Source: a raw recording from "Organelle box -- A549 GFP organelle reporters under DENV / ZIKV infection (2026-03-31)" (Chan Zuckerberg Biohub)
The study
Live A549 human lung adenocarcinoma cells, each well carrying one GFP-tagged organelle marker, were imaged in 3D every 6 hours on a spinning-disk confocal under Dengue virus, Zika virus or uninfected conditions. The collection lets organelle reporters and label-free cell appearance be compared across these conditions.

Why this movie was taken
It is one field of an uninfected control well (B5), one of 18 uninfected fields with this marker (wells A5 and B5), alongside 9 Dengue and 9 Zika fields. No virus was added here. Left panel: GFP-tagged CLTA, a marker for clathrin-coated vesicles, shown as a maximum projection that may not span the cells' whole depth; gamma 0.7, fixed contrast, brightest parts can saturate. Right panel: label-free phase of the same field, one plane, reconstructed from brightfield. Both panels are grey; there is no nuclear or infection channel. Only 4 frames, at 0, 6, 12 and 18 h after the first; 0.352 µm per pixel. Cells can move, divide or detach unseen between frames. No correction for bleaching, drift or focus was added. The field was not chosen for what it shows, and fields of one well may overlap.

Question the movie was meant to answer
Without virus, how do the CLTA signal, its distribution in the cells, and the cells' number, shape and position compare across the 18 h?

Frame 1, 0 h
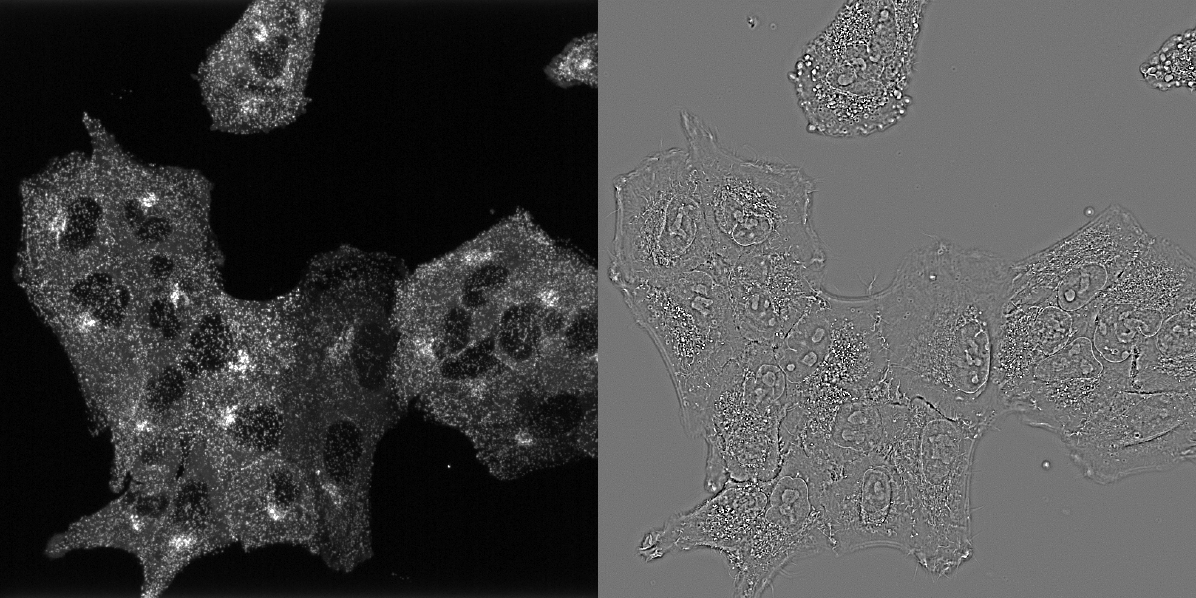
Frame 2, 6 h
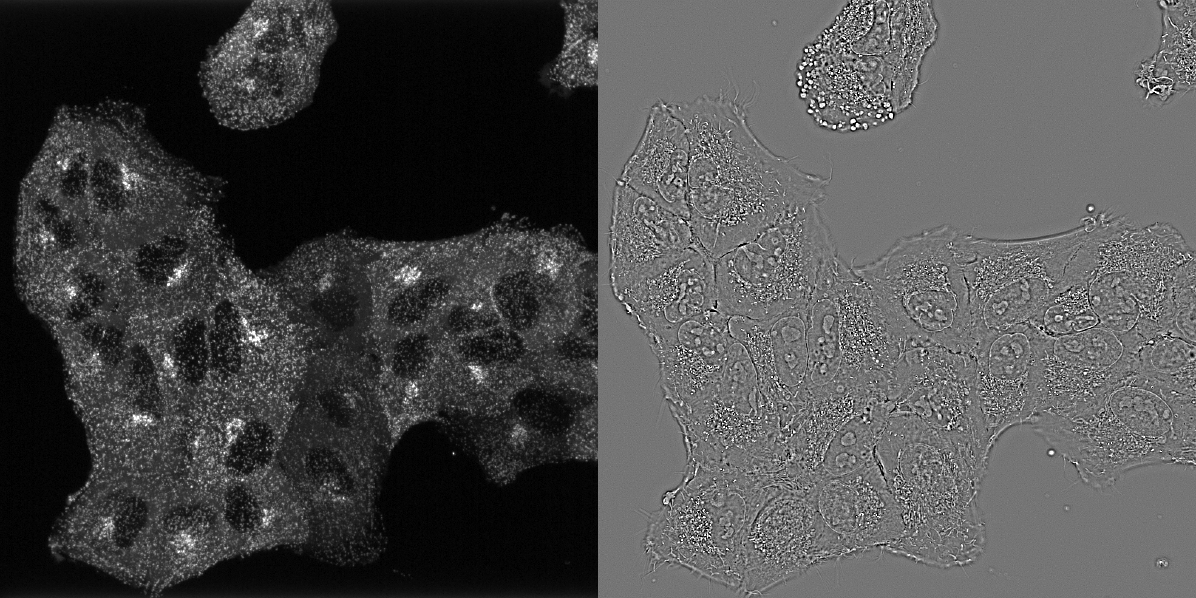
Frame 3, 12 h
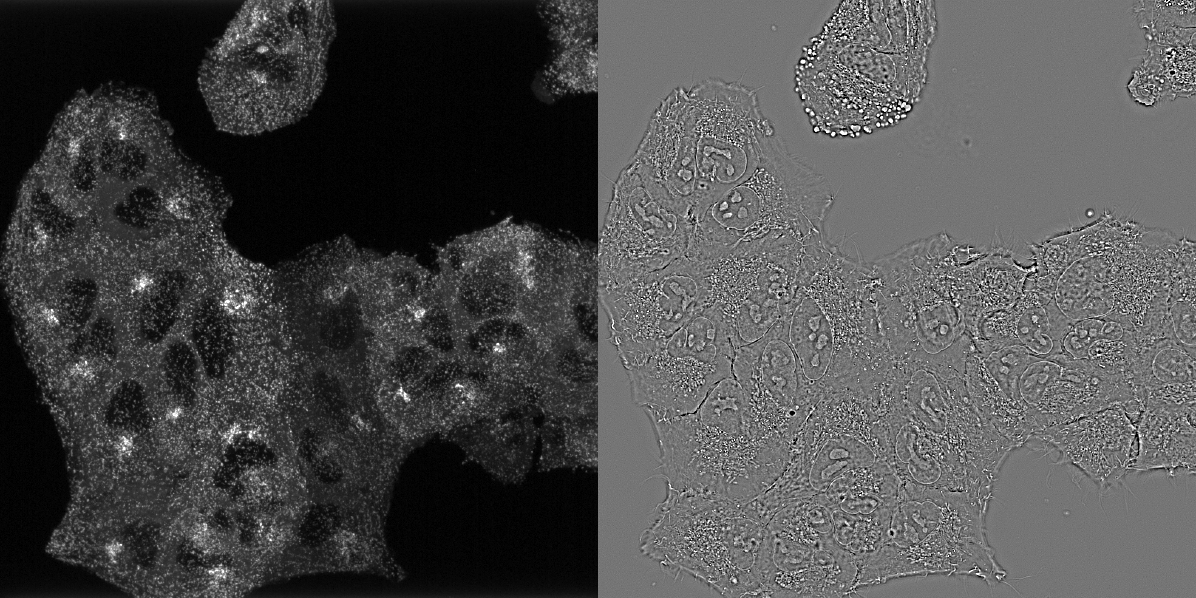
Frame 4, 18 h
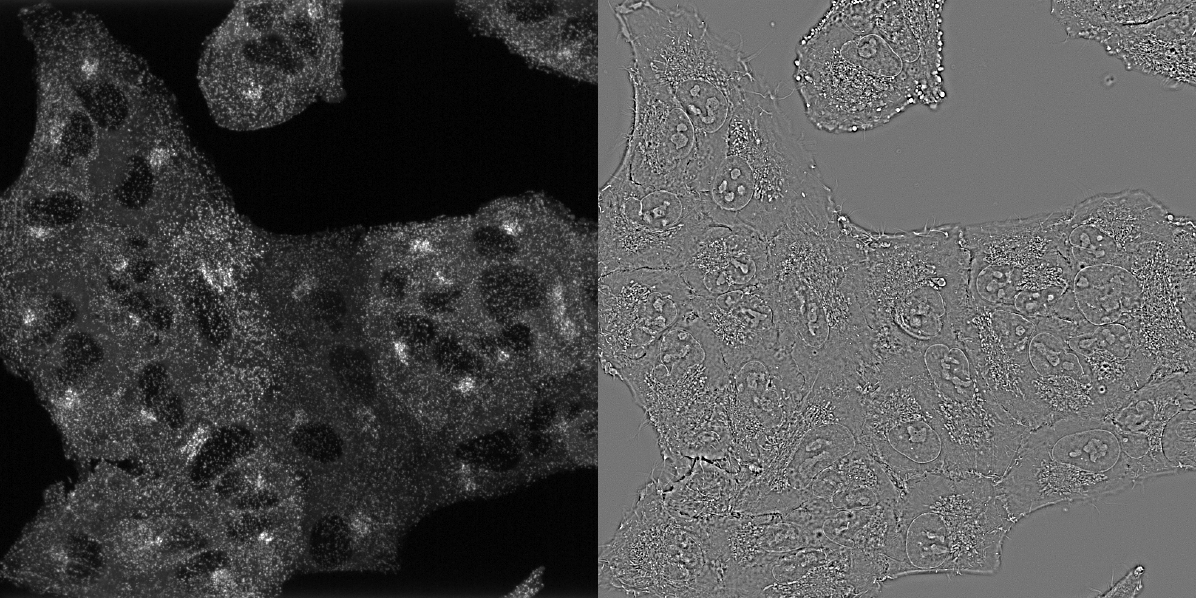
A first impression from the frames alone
Possible fragmented or micronucleated daughters after an unseen division. Between 12 and 18 h one large nucleus is replaced by more than a clean pair. The close-up shows a chain of about half a dozen small CLTA-poor areas of unequal size, with two small juxtanuclear clusters among them. This revises my earlier reading of two similar daughter nuclei. Two daughters with lobed nuclei or micronuclei after chromosome missegregation would give this pattern, and clathrin also helps stabilise kinetochore fibres in mitosis. Daughters still flattening after mitosis, with folded nuclei, or vacuoles excluding CLTA are alternatives. There is no nuclear channel.

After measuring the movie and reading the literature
Two likely daughter cells with lobed nuclei
In one uninfected lung-cancer cell, a large nucleus seen at 12 hours was replaced by 18 hours by two half-sized nuclei (the division itself was not filmed), each split into two large lobes and perhaps a small extra piece, a shape also seen in several other cells, so broken or micronucleated nuclei are possible but not shown.

What is missing comes first. There is no DNA stain, no 3D view and no frame between 12 and 18 h, so separate pieces, missegregation and the division itself cannot be shown directly.

The observation holds for this one cell. At 12 h it has one large elongated nucleus with several nucleoli and one clathrin cluster. At 18 h there is a chain of six small CLTA-poor areas with two clusters.

Phase explains most of the chain. There are two groups, each with two rimmed compartments holding a nucleolus, beside its own cluster. The four compartments measure 58 to 91 µm², and the groups total about 170 and 165 µm² against 359 µm² before. The halving fits two daughters. Matching neighbours by hand gives six nuclei at 12 h and seven at 18 h, but one match is faint.

I added a control of 400 random cytoplasmic ellipses per size. Three of four main compartments (0.63-0.64) exclude CLTA more than nearly all controls. The fourth (0.80) is borderline, though it has a rim and nucleolus. The upper 30 µm² area (0.53) lies below every control, which favours a nuclear lobe or small separate body over a chance gap. The lower small area (1.05) is not a void.

I also scored whole phase frames by eye, unblinded. Lobed or clefted nuclei occur in at least 4 other nuclei of about 22 in this frame, and in 4 of 5 other movies, from uninfected, Dengue and Zika wells. Some uninfected nuclei have more lobes than this pair. The shape is therefore ordinary in these fields. No comparison between conditions is claimed.

The best reading is two recent daughters with lobed nuclei, about 65%. At least one separate piece remains possible, about 25%: some rims look closed, and the upper area is a fair candidate. The main compartments are too large and nucleolus-rich to be ordinary micronuclei. Why the nuclei are lobed is untested, and so is any role of clathrin or its tag in mitosis.

Could processing have produced it? The projection can lay puncta over one nucleus and split its void, and it does so in ordinary nuclei, so void number alone means little. The phase rims are independent of GFP, but one plane can cut a folded nucleus into apparent pieces. That is the main doubt about fragmentation.

The record has no paper. The nearest paper I opened describes lobulated G1 nuclei from faulty envelope reassembly in YB-1-depleted HeLa cells. Only this single, likely ordinary, example in tagged A549 cells is left as new.

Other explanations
(1) Fragmented, multinucleated or micronucleated daughters after missegregation, about 25% for at least one separate nuclear piece. For: closed rims; the upper 30 µm² area has ratio 0.53, below all 400 cytoplasmic controls, with a faint rim. Against: main compartments of 58-91 µm² with nucleoli are too large for ordinary micronuclei (established knowledge); both daughters are alike; lobed nuclei are common here. No DNA stain and no 3D test, and missegregation was not observed.
(2) No division, a neighbour moved in and one nucleus was missed, about 10-15% (about the event, overlaps the shape rivals). For: 4 frames, shifts of about 40 px, one faint match. Against: paired half areas, similar nucleoli and clusters, no unmatched second nucleus.
(3) Vacuoles or puncta-free gaps explain all voids, about 3% for the four main ones. This does explain the small lower one (ratio 1.05).
(4) Effect of the clathrin tag on mitosis: untestable, as there are no untagged cells.

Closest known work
Nearest opened: PMC4350100 (passages). YB-1 knockdown HeLa cells form lobulated nuclei at G1 from defective envelope reassembly at telophase, without multipolar spindles. Same: lobed nuclei after division without needing missegregation. Differs: knockdown with envelope markers. Left as new: only one example in unperturbed tagged A549 cells, without DNA or envelope markers.
PMC10822581 (passages opened): toroidal nuclei and micronuclei as markers of chromosomal instability, toroidal ones in 80% of screened lines. Same: non-oval nuclei bounding cytoplasm. Differs: ring shape and automated scoring; no ring shown here.
PMC7290758 (passages opened; abstract): compact Golgi typical of G1 in RPE1. Same: compact juxtanuclear cluster. Differs: Golgi marker; no lobed nuclei in what I read.
PMC3702553 (not opened; abstract): clathrin heavy chain and kinetochore fibres, not tested here.
PMC10308086 (not opened; abstract opening): nuclear shape arises by deformation after mitosis.

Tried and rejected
Automatic counts of small CLTA voids in 24 frames: they find the case but also split ordinary nuclei and sheet edges, so they cannot compare conditions. Following lobed nuclei from 12 to 18 h in the right sheet: identities too uncertain to say lobes resolve. Every void as a nuclear piece: rejected for the lower small one (ratio 1.05). A difference between infected and uninfected wells: not tested, as eye counts were unblinded and fields few. Rates of lobed nuclei or micronuclei in untreated A549: searches gave no usable figure.

